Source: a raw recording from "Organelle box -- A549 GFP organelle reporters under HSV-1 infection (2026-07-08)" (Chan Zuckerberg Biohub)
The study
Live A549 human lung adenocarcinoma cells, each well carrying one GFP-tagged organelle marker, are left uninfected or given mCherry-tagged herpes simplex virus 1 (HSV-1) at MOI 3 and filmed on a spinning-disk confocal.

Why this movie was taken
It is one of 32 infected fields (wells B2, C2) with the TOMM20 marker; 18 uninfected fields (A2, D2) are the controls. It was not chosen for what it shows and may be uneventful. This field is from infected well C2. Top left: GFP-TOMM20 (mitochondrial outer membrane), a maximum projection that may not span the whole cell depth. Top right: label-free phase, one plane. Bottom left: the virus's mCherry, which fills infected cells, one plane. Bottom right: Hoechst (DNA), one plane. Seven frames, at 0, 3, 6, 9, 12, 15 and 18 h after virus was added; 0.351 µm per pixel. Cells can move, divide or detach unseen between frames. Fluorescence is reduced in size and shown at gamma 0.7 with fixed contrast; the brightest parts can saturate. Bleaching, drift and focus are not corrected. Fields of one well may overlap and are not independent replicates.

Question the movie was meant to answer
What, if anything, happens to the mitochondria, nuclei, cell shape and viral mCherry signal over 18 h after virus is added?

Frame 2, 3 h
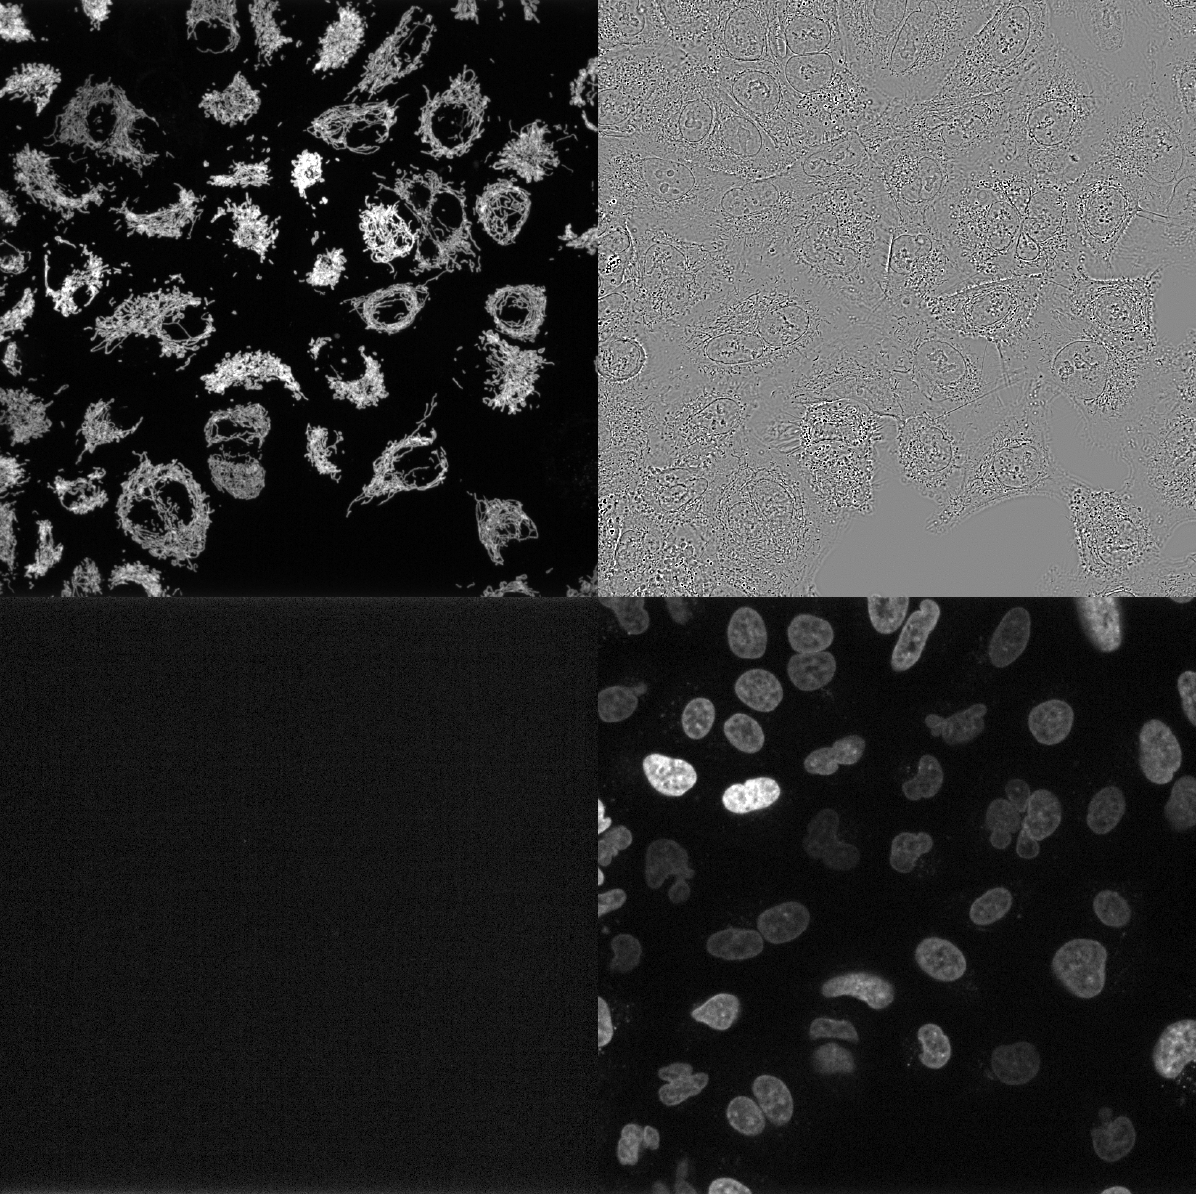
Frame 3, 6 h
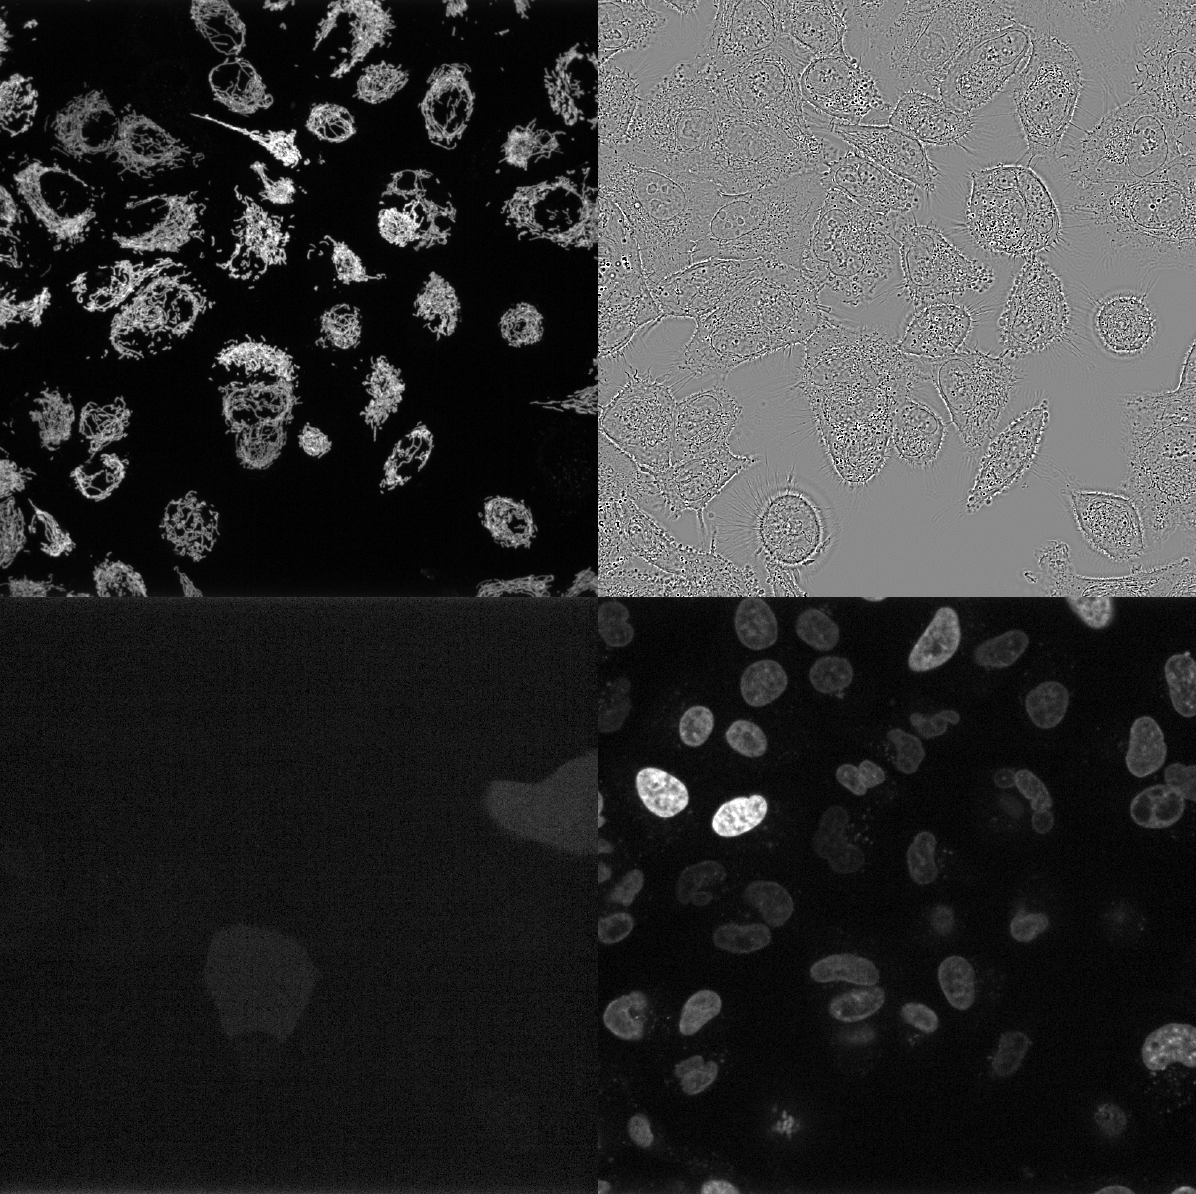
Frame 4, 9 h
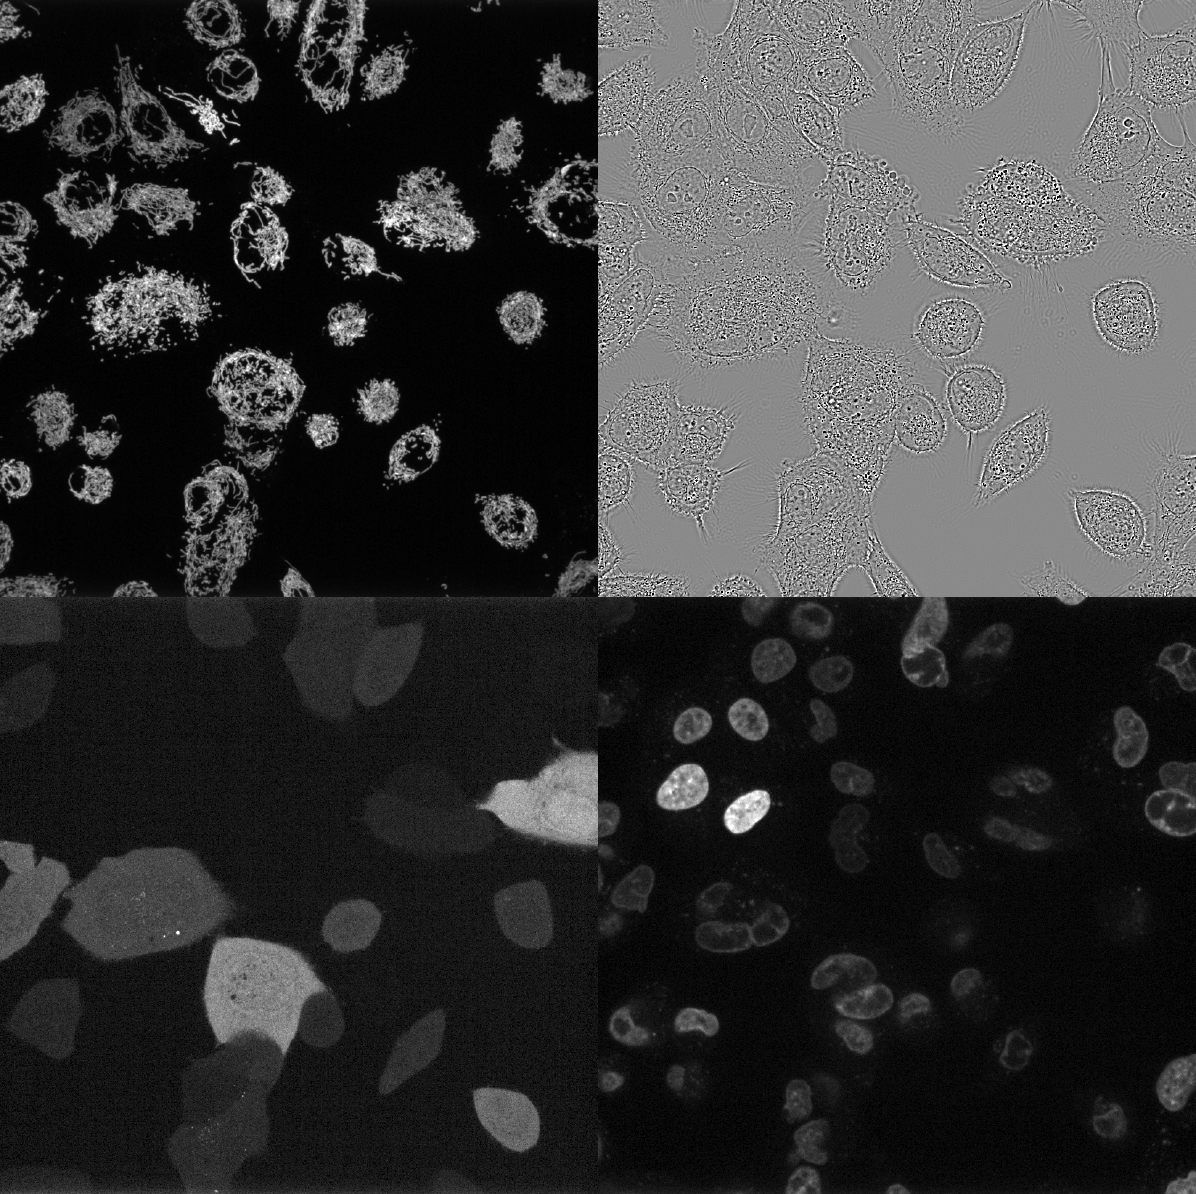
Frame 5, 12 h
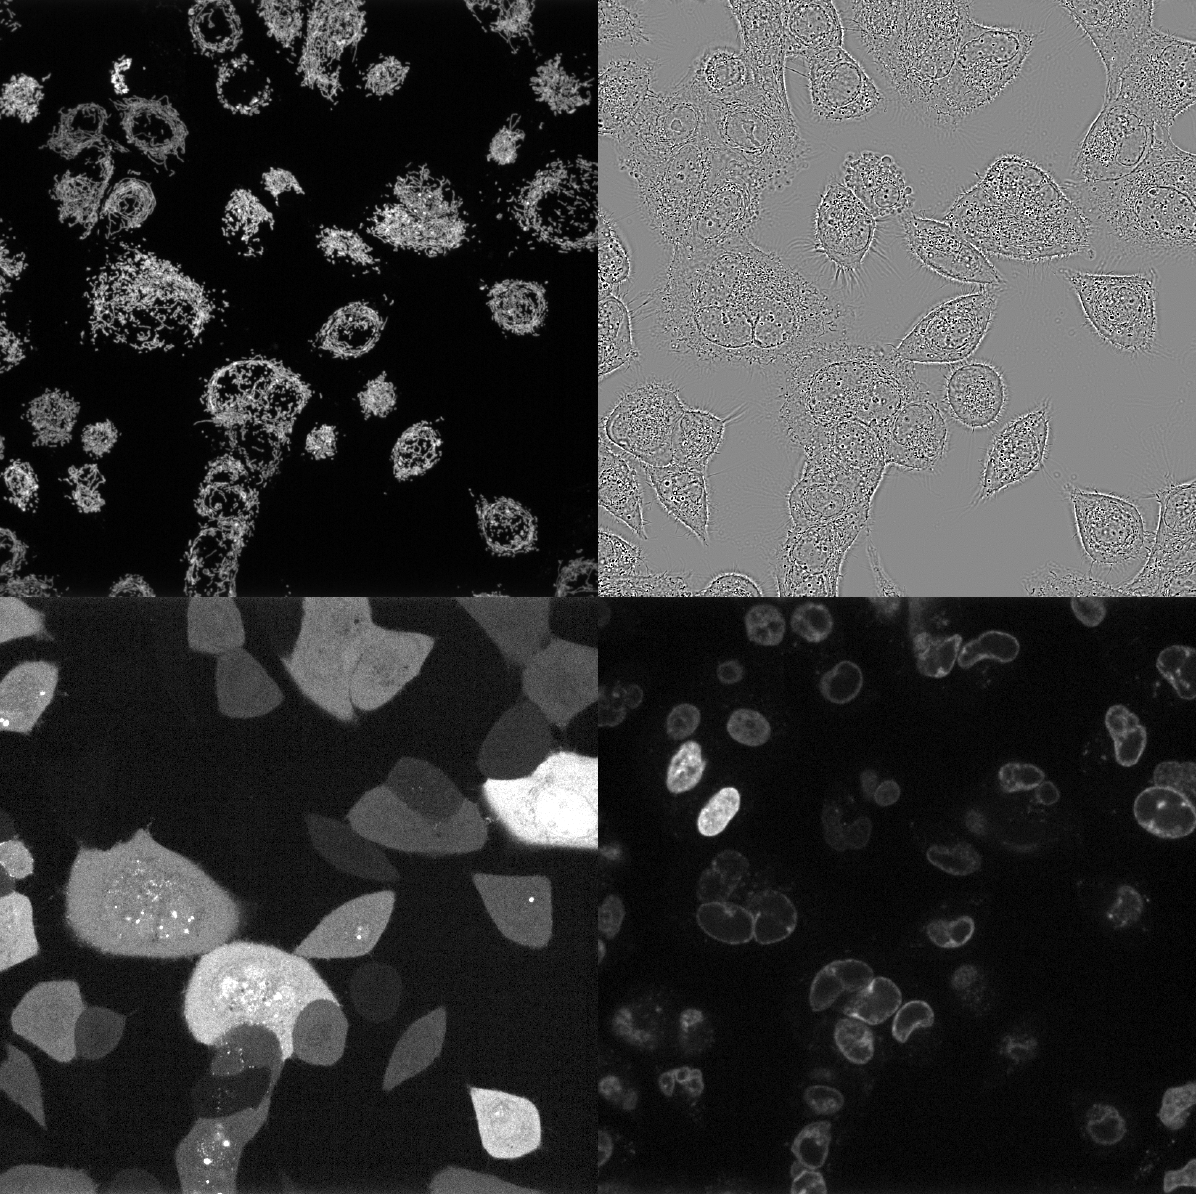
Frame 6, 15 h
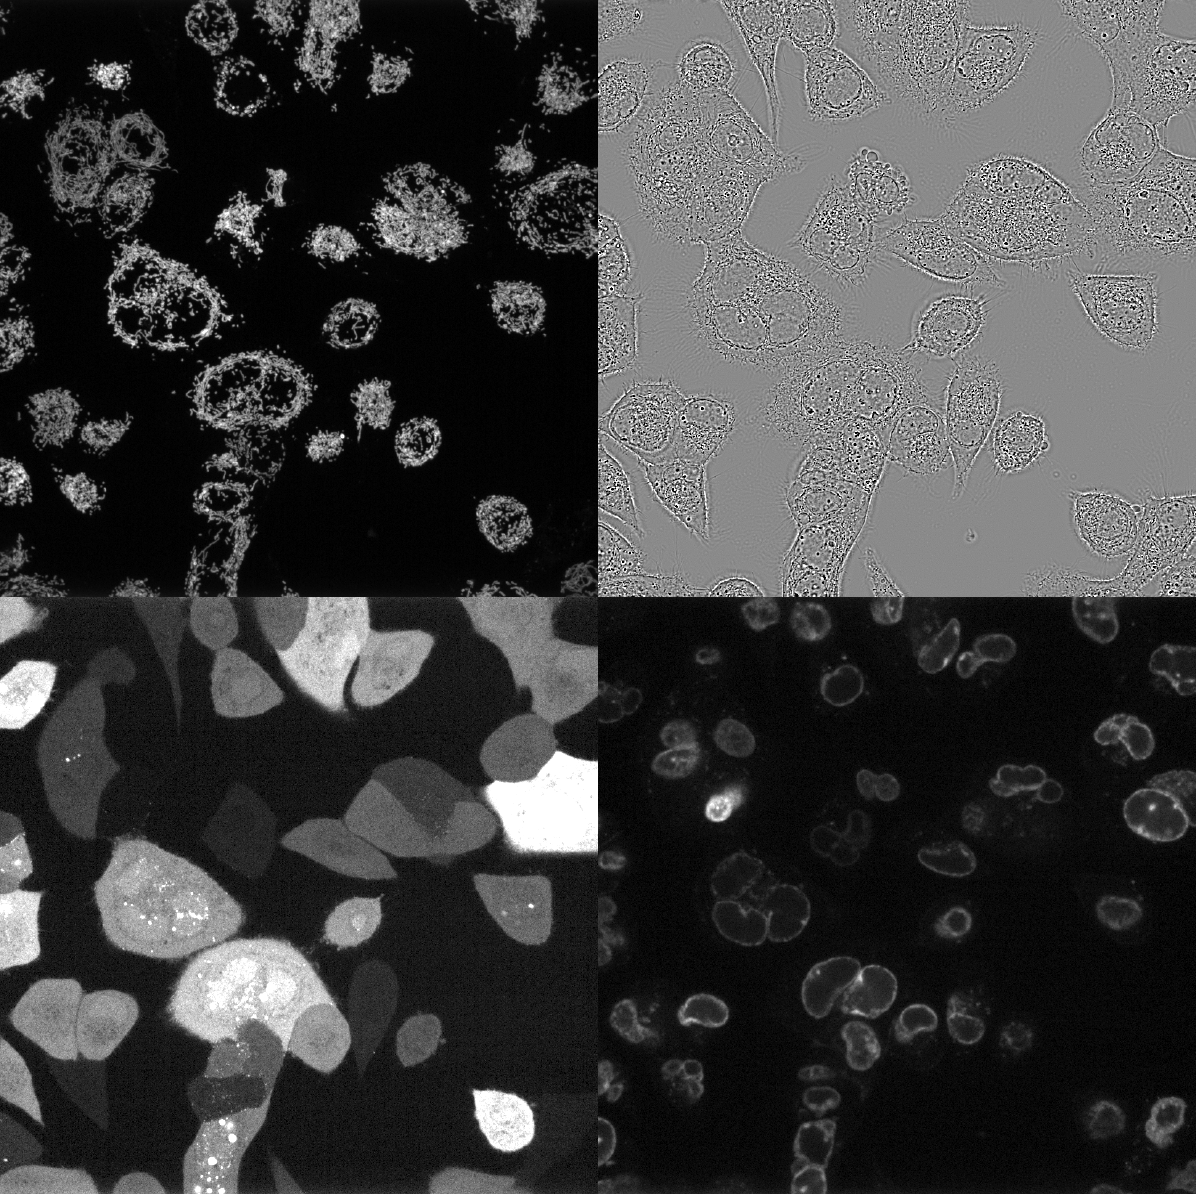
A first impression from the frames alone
Probable local cell fusion, starting early and in one case before strong mCherry. Frames: at three places separate mitochondrial networks are followed by one evenly mCherry-filled outline holding two or three nuclei. The first is present by 6 h, when mCherry is only just detectable, and the upper-left pair was at or near background at 12 h yet shared one level at 15 h. Established: HSV-1 glycoproteins can fuse cells, but this is uncommon in infection (PMC5962101). Inference: the 6 h case leaves little time for newly made glycoproteins, so fusion by input virions, or sister cells rejoining through an unfinished cytokinesis bridge, deserves consideration. Most touching cells keep sharp mCherry boundaries, so some cell pairs appear to be permissive and others not. Overlap in a single plane remains an alternative.

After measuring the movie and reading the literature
Neighbouring lung cells probably fuse in herpes infection
At three places in one film of herpes-infected lung cells, separate neighbours come to share the virus's red marker and, hours later, evenly mixed mitochondria, so they have probably fused, while most touching neighbours stay separate.

The deciding tests, a membrane dye with depth and a block of the viral fusion proteins, cannot be run on these data. What can be tested is whether two cells come to share a soluble protein and then their mitochondria. In 3 of 3 places named in this field they do.

The best case sits beside the open gap. At 3 h a cell with bright mitochondria and few granules meets a granule-rich cell about half as bright, across a sharp border. At 6 h both lie in one faint mCherry sheet, flat across the former border and near background in the next cell. Their mitochondria still differ 1.8 fold; this falls to 1.2 at 9 h and 1.1 at 12 h. The upper-left pair follow the same order later: shared mCherry at 15 h with a ratio of 1.42, then 1.11 at 18 h. The trinucleate mass starts from a cell that probably holds two nuclei already, so it needs one fusion; its smaller difference (1.2-1.3) disappears by 9 h.

In three other infected movies, 3 of 6 candidates share mCherry and 1 is probable. Only one, in B_2_0, also shows mitochondrial convergence. Two in B_2_4 share mCherry but their mitochondria stay different, and two candidates were not fusion; one of these shared an outline at 15 h and differed at 18 h. Two uninfected movies show none by eye, without a cytoplasmic marker. Most touching pairs in this field differ by more than 25%, and random pairs match within 5% about 3% of the time.

The GFP panel is a projection and could make overlapping networks look mixed. That would not dim the bright half while the dim half brightens, as in the first case, but it remains possible for weaker ones. Uneven mCherry in that cell at 12 h also counts against complete mixing.

The cause is inferred. Input virions act within 30-45 minutes to 3 h in susceptible cells (PMC1779275); here cells are separate until at least 3, 3 and 12 h. Salubrinal-promoted HSV-1 fusion in Vero cells still worked with drug added at 4 h (PMC5962101), so a merger between 3 and 6 h does not demand input virus. Unlike partners argue against rejoining sisters. New glycoproteins are the simplest inference. The virus strain is not given, so a syncytial mutation is open. HSV-1 fusion is well known; only the A549 setting and readout are new.

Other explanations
1. Overlap, projection or equal level by chance. GFP is a maximum projection, so one network over another could look mixed; mCherry is one plane. For: B_2_0 centre shares an outline at 15 h but shows a step at 18 h (57 v 77-82); B_2_4 networks do not converge. Against, in A: the dim half brightens but the bright half also dims (568 to 459), which overlap alone does not predict; mCherry stays shared in A-C. 10-25% for any one event, about 8% for all.

2. Input virions. For: ANG path fused CHO-nectin-2 cells within 30-45 min without protein synthesis (PMC1779275); gK mutants form entry-mediated syncytia (PMC12499918). Against: A is separate at 3 h, B at 3 h with networks still apart at 6 h, C at 12 h. Progeny virions acting later are not excluded. 15-20%.

3. Sister cells rejoining. For: close pairs and binucleate cells also occur in controls; B starts with two nuclei in one network. Against: A and C partners differ 1.7-1.9 fold in TOMM20. Weaker against B (1.2-1.3). About 5% in A and C, 10% in B.

4. Spontaneous fusion without virus. No event seen in two controls, but the test is weaker there. About 10%.

5. Engulfment. Against: nuclei persist and mCherry and mitochondria become even. About 3%.

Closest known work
PMC5962101 (opened), the nearest. Same: HSV-1 cell fusion at MOI 0.5-3. It says fusion is rare in HSV-1 infections and is promoted by syncytial mutations or salubrinal; salubrinal worked fully when added at 4 h, half at 6 h, not at 8-10 h. Differs: Vero/BHK cells, drug, fixed endpoints.

PMC1779275 (opened). Fusion by ANG path virions on CHO-nectin-2, 30-45 min to 3 h, MOI 50. Differs: syncytial strain, much earlier.

PMC12499918 (opened). Syncytial gK mutants; some fusion on entry with DNA replication blocked, Vero cells. Differs: mutants, no organelle imaging.

PMC10892784 (opened). Hyperfusogenic ANG gB in a virus-free fusion assay.

PMC3698045 (not opened; abstract only). GFP HSV-1 in A549; no fusion mentioned there.

LEFT AS NEW: only the setting, sparse fusions in A549 cells read from unmatched mitochondrial brightness. No such report was found in the searches made.

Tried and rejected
Shared outline alone as proof: rejected, since B_2_0 centre has it at 15 h and a step at 18 h. C_2_3 left: rejected, a step is visible. My earlier statement that mitochondria mix in B_2_4: withdrawn, ratios do not converge. Hoechst equalisation in C (198 v 457 to 119 v 140): not used as proof, because Hoechst fades in infected nuclei. Nuclear masks in A merged touching nuclei and were not used. First late mCherry points in A and B scattered (A 598 v 898 and B 368-493 at 12 h) through bright nuclei, granules or saturation; cytosolic boxes replaced them, still uneven in A at 12 h. Multinucleate counts in controls: not possible without a cytoplasmic marker. C_2_3 column: kept as probable, because nuclei cannot be followed from 6 to 9 h.

